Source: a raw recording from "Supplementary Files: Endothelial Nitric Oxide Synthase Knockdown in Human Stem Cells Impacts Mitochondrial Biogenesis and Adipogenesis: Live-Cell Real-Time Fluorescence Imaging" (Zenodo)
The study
The authors knock down endothelial nitric oxide synthase (eNOS, NOS3) in human adipose-derived mesenchymal stem cells with an inducible lentiviral vector, and follow the cells in adipogenic medium (insulin, IBMX, dexamethasone).

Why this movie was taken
It is one of three time-lapses in which knockdown cells are cultured either with stained control cells or with mitochondria purified from control cells. Here the cells receive dye-stained cell-free mitochondria; the time of addition is not recorded. Green is the TurboGFP reporter of the knockdown vector, red is MitoTracker Red CMXRos (mitochondrial dye), blue is Hoechst 33342 (DNA). Red over green looks yellow, blue over green cyan. There is no lipid stain. Live cells on glass, 37 C, 5% CO2, one colour-merged panel, 373 frames. The authors label it days 1 to 12, unverified; frame interval and scale are unknown. Video 3 carries the following days but appears to show a different field. The green haze flickers and the brightest green is saturated, so brightness cannot be compared over time. The record does not say whether the knockdown cells were themselves stained with the red dye.

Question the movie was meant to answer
How do eNOS-knockdown cells behave in adipogenic medium with added cell-free mitochondria, and where is the red mitochondrial signal relative to the green cells over time?

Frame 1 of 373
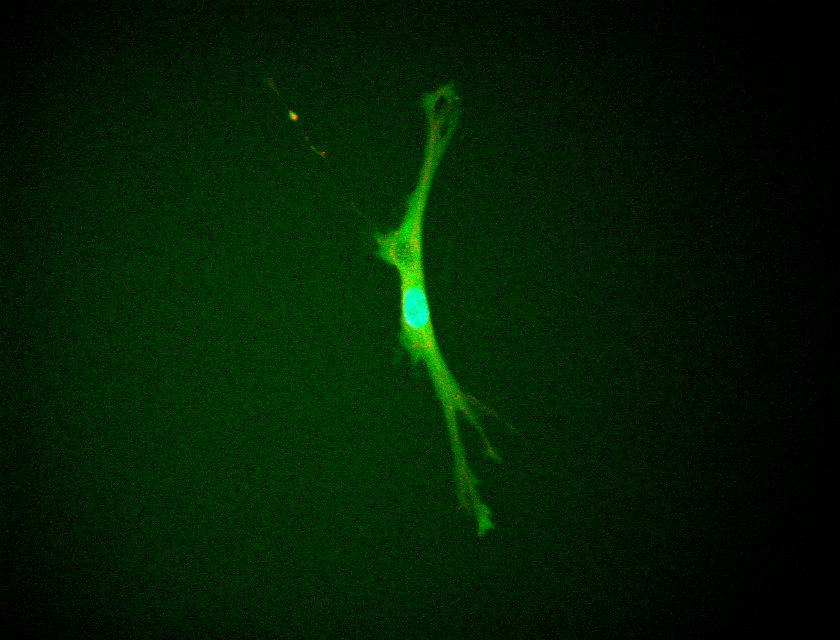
A single mesenchymal stem cell sits alone on the glass, still spindle-shaped and apparently uncommitted. TurboGFP fills its cytoplasm, so it carries the knockdown vector, although the reporter does not measure how much eNOS remains. eNOS normally makes nitric oxide, which in other cells supports mitochondrial biogenesis. Insulin, IBMX and dexamethasone normally push such stem cells through the C/EBP and PPARγ programme toward rounded, lipid-storing adipocytes, a change that demands mitochondrial capacity. The experiment asks how knockdown cells fare in this medium when given mitochondria from control cells.

The cell has one smooth, oval, Hoechst-stained nucleus, with no sign of division or death. It is polarised and adherent, with a long arm ending in a spread lamella, branched processes at the opposite end and a short side protrusion. I see no cluster of round, dye-excluding vacuoles that would hint at lipid droplets.

MitoTracker signal already runs as fine threads and grains around the nucleus and into the arms, like a native network. It could be the cell's own stained mitochondria, dye that leaked from the added ones, or uptake. Beaded MitoTracker fragments line up with a thin strand from the side protrusion; one also carries TurboGFP, so this is probably a retraction fibre with cell-derived material rather than arriving free mitochondria.

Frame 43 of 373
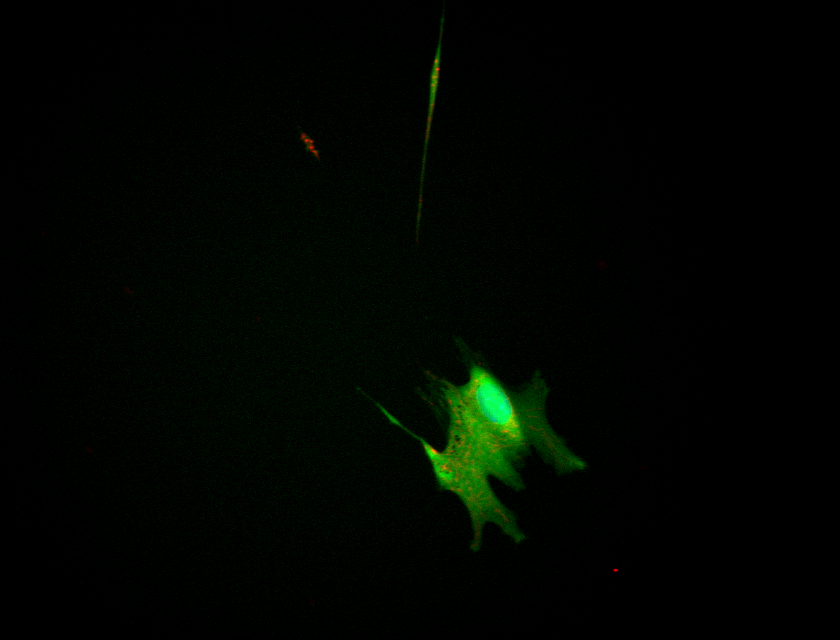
The stem cell is migrating and remodelling its shape, and it is losing its hold on its longest arm. From a spindle it first sent that arm out of view and fanned its opposite end into several lamellae. As the body crept away, the arm thinned to a beaded thread; the stump on the cell side then withdrew, and no link is visible now. The arm holds TurboGFP and MitoTracker grains, which gather in a swelling. It may be stranded, or a tether too thin to see may remain. Probably traction at the front outpaced release of the rear adhesion.

The older strand fragment has stayed on the glass, drawn from beads into a spindle rich in MitoTracker, which supports the retraction-fibre reading. So some extracellular MitoTracker signal here comes from the cell, not from the added mitochondria.

Inside, MitoTracker threads extend into new protrusions and become dense beside the nucleus, as expected of organelles carried on microtubules. Far from the cell, a MitoTracker particle with no visible TurboGFP settled on the glass at frame 14 and has stayed; it could be added mitochondria or stained debris. Others drift past, and I see no uptake. The cell is flat with one intact nucleus; a few tiny dark spots are insufficient to suggest lipid.

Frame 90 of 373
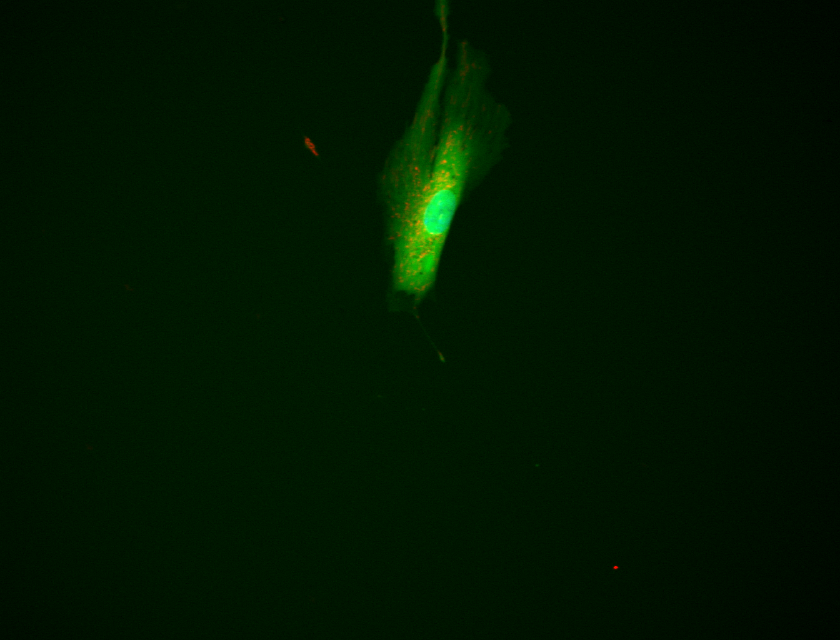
The stem cell has reversed course and now migrates back along the path of its old arm. A thread between arm and body came back into view, so a tether probably survived unseen, although renewed contact and fusion would look similar. The arm's far tip let go and the strand shortened and thickened toward the body, carrying MitoTracker grains with it until it merged beside the nucleus. Probably actomyosin tension recovered this cytoplasm. A second long arm, sent the opposite way, beaded and also withdrew, bringing its MitoTracker grains back into the cell. New lamellae then spread on one flank and swung round to become the front, leaving a fine retraction fibre behind.

The new lamellae hold little MitoTracker at first, while threads stay dense around and behind the nucleus. This fits actin-driven protrusion with mitochondria following later along microtubules.

The older MitoTracker-rich fragment and the settled particle remain on the glass, and other particles only pass by, so I see no uptake. The cell stays flat and motile, with one intact nucleus and no lipid-like vacuole cluster, so adipocyte rounding has not visibly begun.

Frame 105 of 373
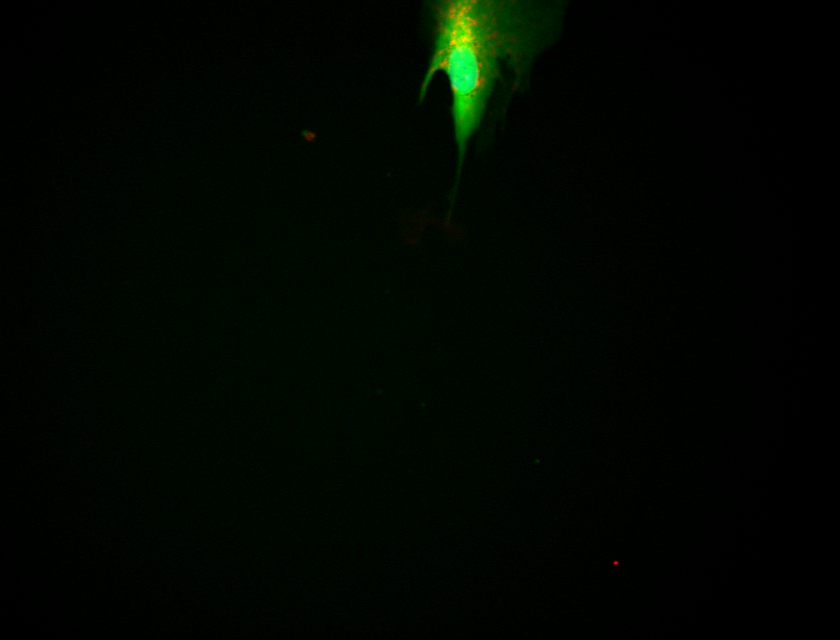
The stem cell keeps migrating along its old arm path, with its front now out of view. Its blunt rear drew into a tapered tail that lengthened as the nucleus moved forward, probably because actomyosin contraction pulled against adhesions slow to release. One flank lamella withdrew into a concave edge and then fully retracted; a new side protrusion later grew there, thinned into a second trailing process and shortened again. The other flank stayed broadly spread.

MitoTracker threads now concentrate beside and ahead of the nucleus, leaving only a few grains in the tail, as expected when the body and its microtubule-borne organelles move toward the front.

The shed fragment stretched, then abruptly recoiled into a compact clump with some TurboGFP, which favours elastic, cell-derived material losing an attachment. Faint, blurred MitoTracker material appears near the tail tip, probably floating above the glass; it could be added mitochondria or debris, and I see no uptake. The nucleus remains intact, and no lipid-like vacuoles are visible.

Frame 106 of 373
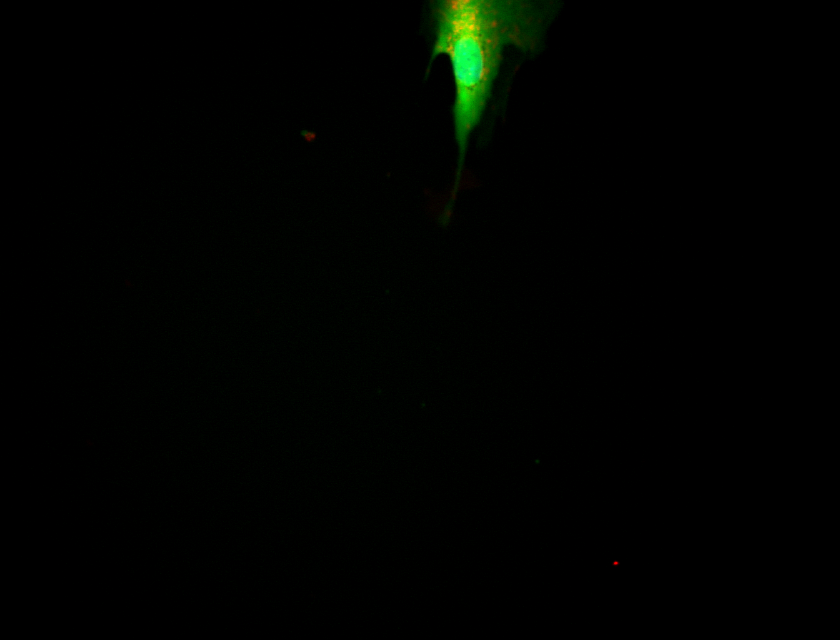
The stem cell is still pulling its body forward while the end of its tail holds on. The nucleus has shifted slightly toward the out-of-view front, whereas the tail tip has hardly moved and now shows a small flared foot, probably a remaining adhesion bearing the contractile load. The second trailing process shortens again in one frame, so its attachment seems weaker. The shed fragment and lone MitoTracker particle have not moved, so these are real cell movements.

The faint, blurred MitoTracker material has changed outline and moved from around the tail tip to lie across the tail, closer to the body. This supports loose material above the glass, although it may be snagged on the tail. A few sharper MitoTracker grains sit in the distal tail beneath or beside it; they could be the cell's own mitochondria or overlapping material. Overlap alone does not show uptake. The nucleus remains intact, with no rounding or lipid-like vacuole cluster.

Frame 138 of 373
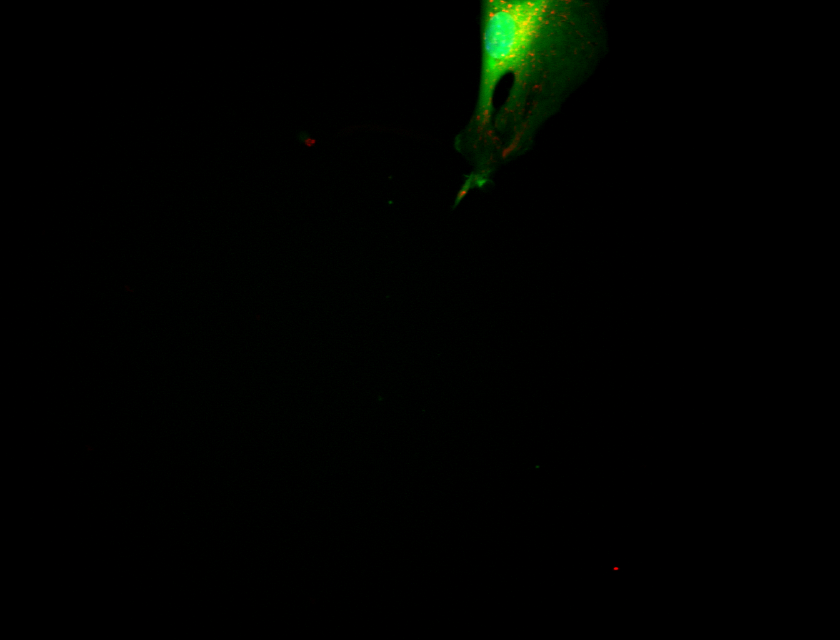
The stem cell has broken its tail and then reversed again. Its body first pulled forward until the tail drew into a thread; the thread vanished, and the tip slid about two nuclear lengths toward the body as a separate spindle holding TurboGFP and MitoTracker. The spindle later travelled back outward, almost to where the tip had held. Contraction toward its own adhesion, crawling of the fragment or a hidden tether could explain this. The old rear then spread into a broad lamella and became the front, bringing the nucleus back into view.

That front now touches the stranded piece through small spiky protrusions. Touch or overlap is clear; fusion or uptake is not. If recovered, this cargo would come from the cell's own tail, mimicking mitochondrial transfer. MitoTracker threads already reach the new front.

The loose MitoTracker material kept its dumbbell outline as it wandered beside the cell, sharpened when the cell blurred, and then drifted away, so it floats above the glass and was not lastingly snagged. A faint arc that moves through the field may be similar material.

One large dark oval beside the nucleus formed as two lobes met around bare glass, so it is a gap, not lipid.

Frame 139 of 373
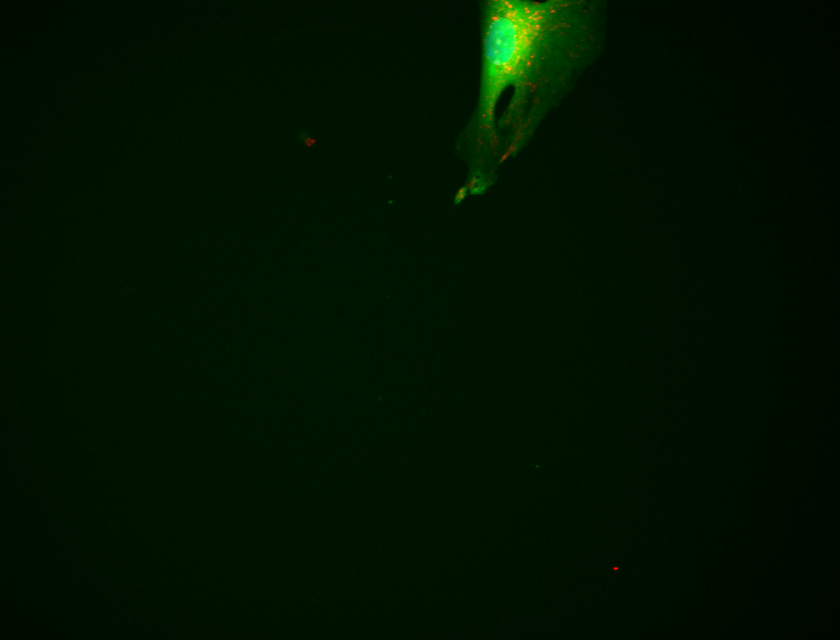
The stem cell continues its reversed crawl, and the new front now overlaps or lies directly against its stranded tail piece. The nucleus has moved a short way toward this front, and the front's tip has advanced from spiky contact to a broader lobe alongside the piece. The piece has become shorter and thicker while its far end barely moved. Probably some tension was released or the front pushed it from behind; fusion remains unproven, as a fine dark notch still separates part of the two.

A MitoTracker streak now lies where they meet, with several threads in the lamella behind it. These are probably mitochondria from the cell's interior moving forward, but the streak could belong to the piece, which the cell itself shed. Neither reading needs a free mitochondrion to have been captured here, although where the cell's internal MitoTracker first came from stays unknown.

The dark oval travelled forward with the body and looks as empty of TurboGFP as the bare glass, still favouring a gap over lipid. The shed clump and lone particle stayed put, so I see no uptake.

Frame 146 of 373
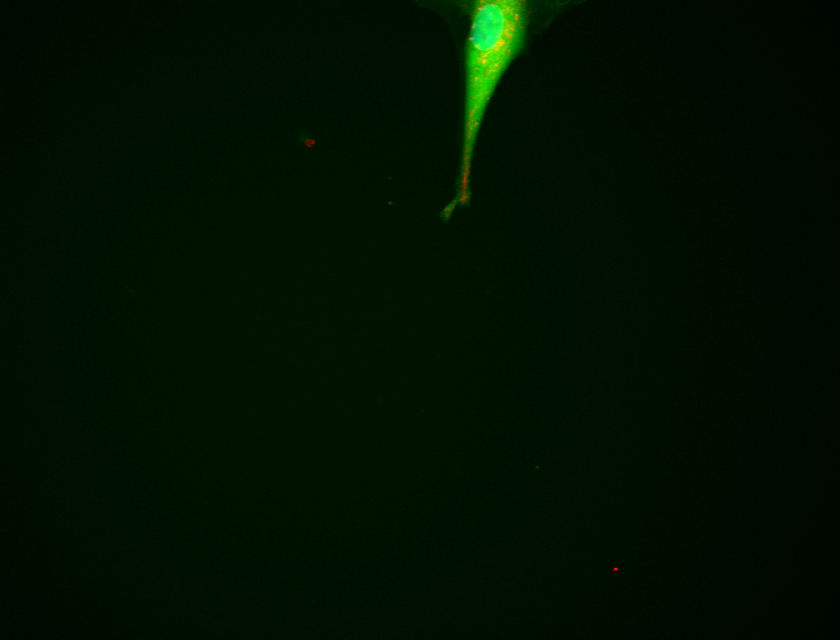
The stem cell has given up its newest front and turned it back into a tail. The lamella first crept past its stranded piece, pushing or carrying it slightly outward, and kept a broad, folded edge while the neighbouring flank lobe withdrew. It then narrowed quickly into a tapered process whose tip hardly moved. Probably the front's actin protrusion weakened while contraction gathered cytoplasm around a tip adhesion that still held. The nucleus has slipped back a little, and faint lamellae now flank the cell body beyond it, so polarity is probably reversing again.

The dark oval vanished as the flank lobe withdrew, which strongly supports a gap between cytoplasmic lobes rather than lipid.

MitoTracker threads, earlier spread through the lamella, now line up along the tail to its tip, as expected when narrowing squeezes the network together. The stranded piece stays pressed against that tip, but I cannot tell whether they have fused. The clump and lone particle remain untouched, so I see no uptake of free mitochondria.

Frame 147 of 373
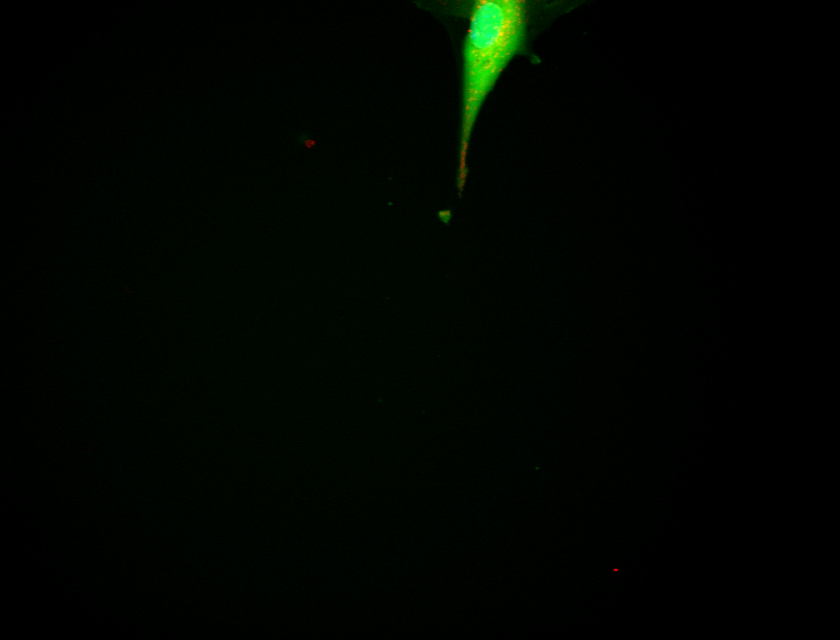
The stem cell has let go of its stranded tail piece, which now lies alone on the glass as a compact clump. In a single frame the piece's near end snapped back toward its far end, which barely moved, while the tail tip lost its small foot and withdrew slightly the other way. Recoil on both sides suggests the contact was sticky and under tension, with contraction in the tail stretching the piece against its own adhesion until something gave. Earlier I thought the front was pushing the piece; at the end, at least, it was probably pulling.

No bridging thread shows even when brightened, so the contact produced no lasting fusion or recovery, and the piece still holds TurboGFP and MitoTracker. A brief exchange cannot be excluded.

MitoTracker threads remain lined up to the tail tip. The nucleus has hardly moved and a small knob now stands out on one flank, so renewed migration away is likely but unproven. The older clump and lone particle stayed put, with no uptake visible.

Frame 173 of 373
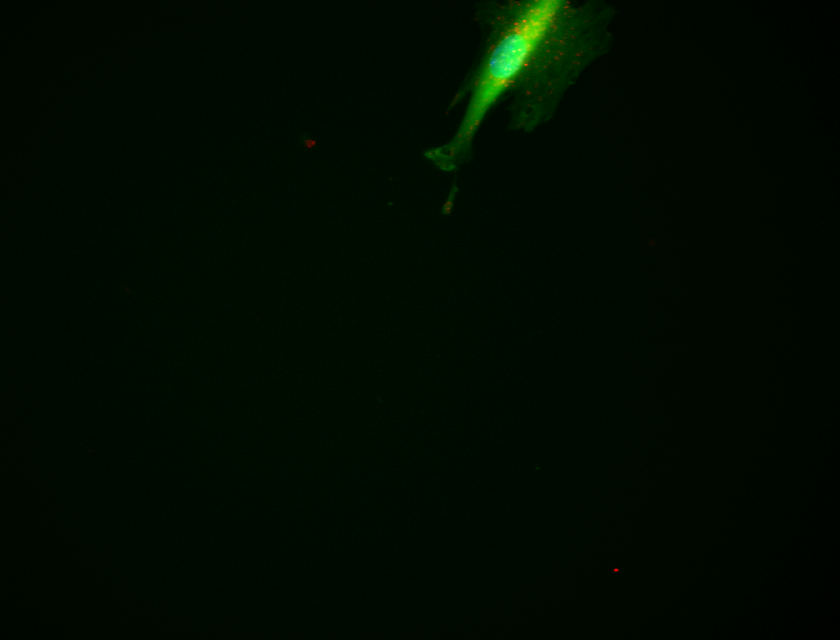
The stem cell first finishes withdrawing its tail, then turns the same end back into an exploring front, so my expectation of migration away held only briefly. The tail quickly shortens while the knob on one flank spreads into a broad lamella. The tail stump then sprouts a ruffled lobe that reaches the stranded piece at frame 165. For about four frames a continuous TurboGFP strand joins the two and lengthens as the lobe draws back, splitting into two prongs; then it parts and the piece stays behind. One prong ends in a fan-shaped foot as the nucleus follows; the other shortens. Probably releasing the tail's tension let actin protrusion restart there.

MitoTracker grains lie along that strand, so the cell and its piece could have exchanged cargo, but the strand may be two touching processes rather than fused cytoplasm. The piece stretches and shifts to and fro throughout, even when no link shows, so it may keep a working cytoskeleton, and it now points a thin strand at the foot.

MitoTracker grains populate the flank lamella, more dispersed than the perinuclear mass, which may reflect spreading rather than fission. Loose MitoTracker particles appear briefly away from the cell, with no visible uptake. Small dark spots in the thin lamellae are insufficient to suggest lipid.

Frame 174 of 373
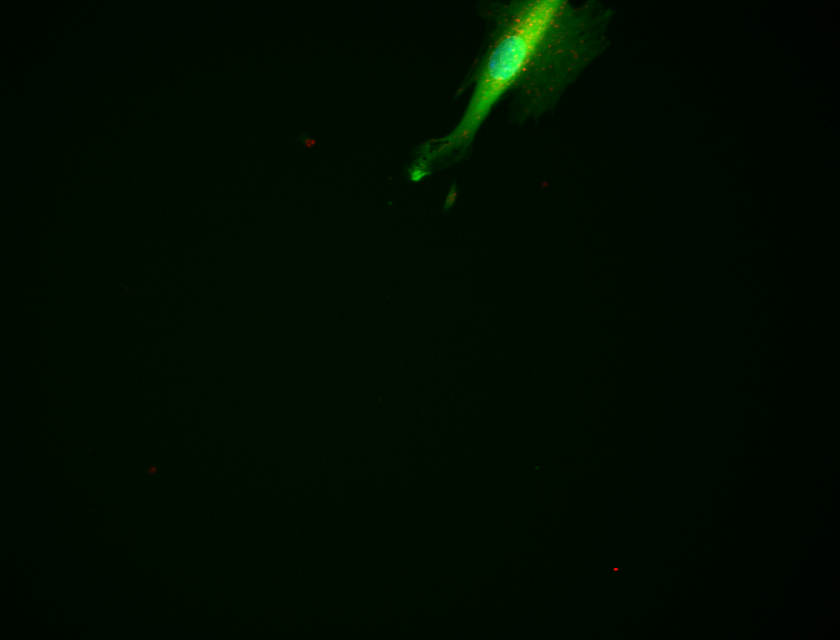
The stem cell keeps extending its new foot, but steers it past the stranded piece. The nucleus barely moves while the foot's tip advances and ends in a dense, TurboGFP-rich fold, probably a ruffle thickened by actin pushing against weak adhesion. The side prong shortens again, and the flank lamella's far edge pulls back slightly and becomes serrated, as if retracting between adhesions.

One opening between folds in the foot has become a cluster of small, roundish TurboGFP-excluding spots. Because they multiply within one frame in freshly spread peripheral cytoplasm, gaps between folds or fluid-filled macropinosomes seem likelier than lipid droplets. In human uterine mesenchymal cells, blocking macropinocytosis reduces uptake of isolated mitochondria [PMC4190914], but these spots hold no clear MitoTracker signal; grains lie only beside them.

The stranded piece has withdrawn its thin strand and shortened into a spindle, its MitoTracker grains now nearer the middle; active contraction or elastic recoil could explain this. It is visibly separate from the foot. Two blurred MitoTracker particles appear elsewhere, apparently floating, and I see no uptake.

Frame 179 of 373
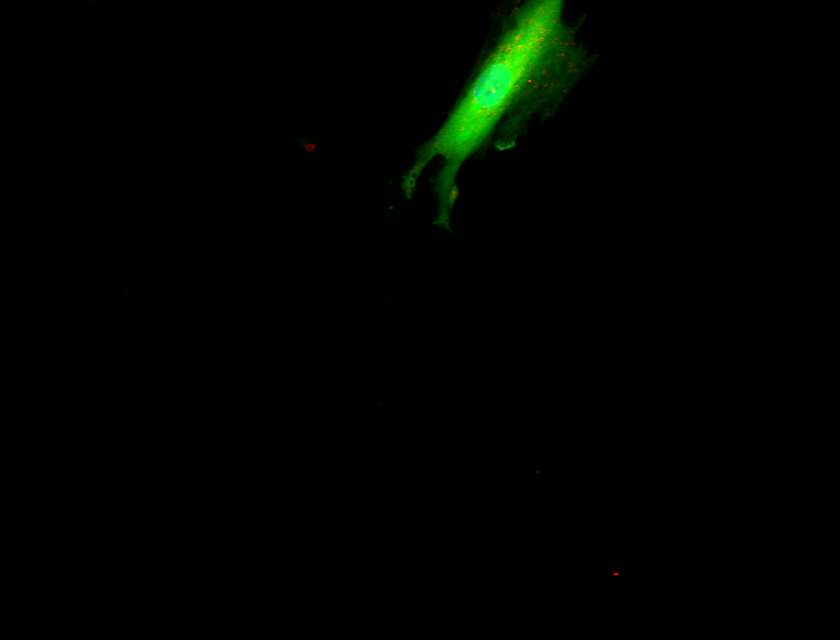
The stem cell moves its leading edge from the foot that bypassed the stranded piece to a new branch growing straight along that piece. The foot first lengthened behind a ruffled tip while a small side spike touched the piece. Within one frame the foot then collapsed, and a looped, ruffling lobe rose around the piece. This lobe became a prong that now reaches past it and ends in a flared foot. Probably competing protrusions share a limited actin machinery, and contact or tugging may favour one branch, though chance is possible. The nucleus follows and the body widens behind the fork.

The piece keeps its outline and MitoTracker grains against the prong's side, so the cell has regained contact, but fusion or engulfment is unproven.

Round TurboGFP-excluding spots change size and number between frames and now line the older prong. Their turnover beside ruffles favours macropinosomes or folds over lipid. Loose MitoTracker particles pass without visible uptake.

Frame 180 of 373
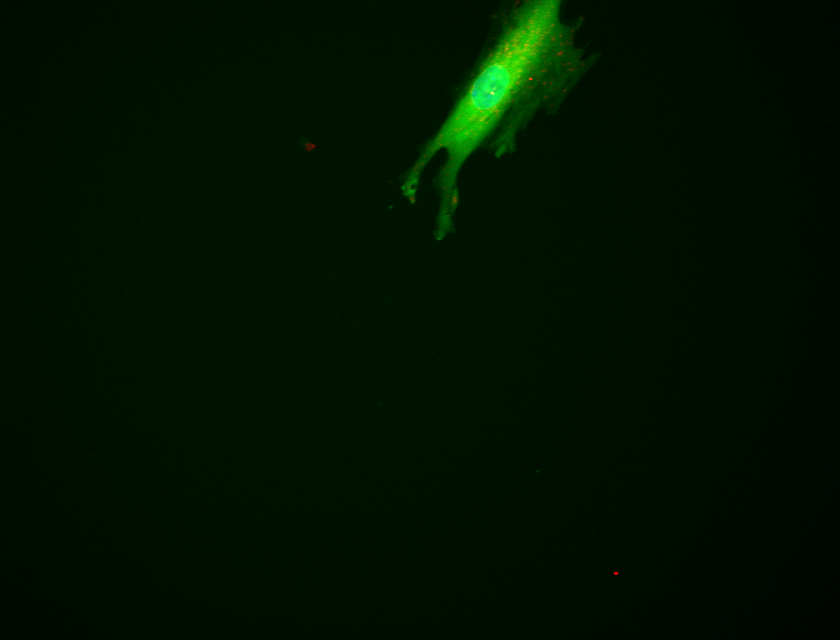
The stem cell keeps both prongs of its fork rather than committing to one. The newer prong has advanced slightly beyond the stranded piece, but its flared, pointed foot has become a blunt, dense fold. The older prong's tip also lies a little farther out, so it has not simply given way to its rival as I suggested. The nucleus has edged forward while the cleft deepens toward it, probably because cytoplasm is being drawn in between two adherent arms.

The stranded piece has shifted slightly in the same direction as the prong, with its two MitoTracker grains still inside. It may be dragged by a sticky contact, but a dark notch near its far end argues against complete fusion.

In the older prong, the round TurboGFP-excluding spots have become an irregular gap among dense folds, strengthening the case for ruffling over stable lipid droplets. MitoTracker grains sit near that tip, probably the cell's own. The flank lamella's curled ruffle has changed into short fingers. The shed clump and lone particle remain apart, with no visible uptake.

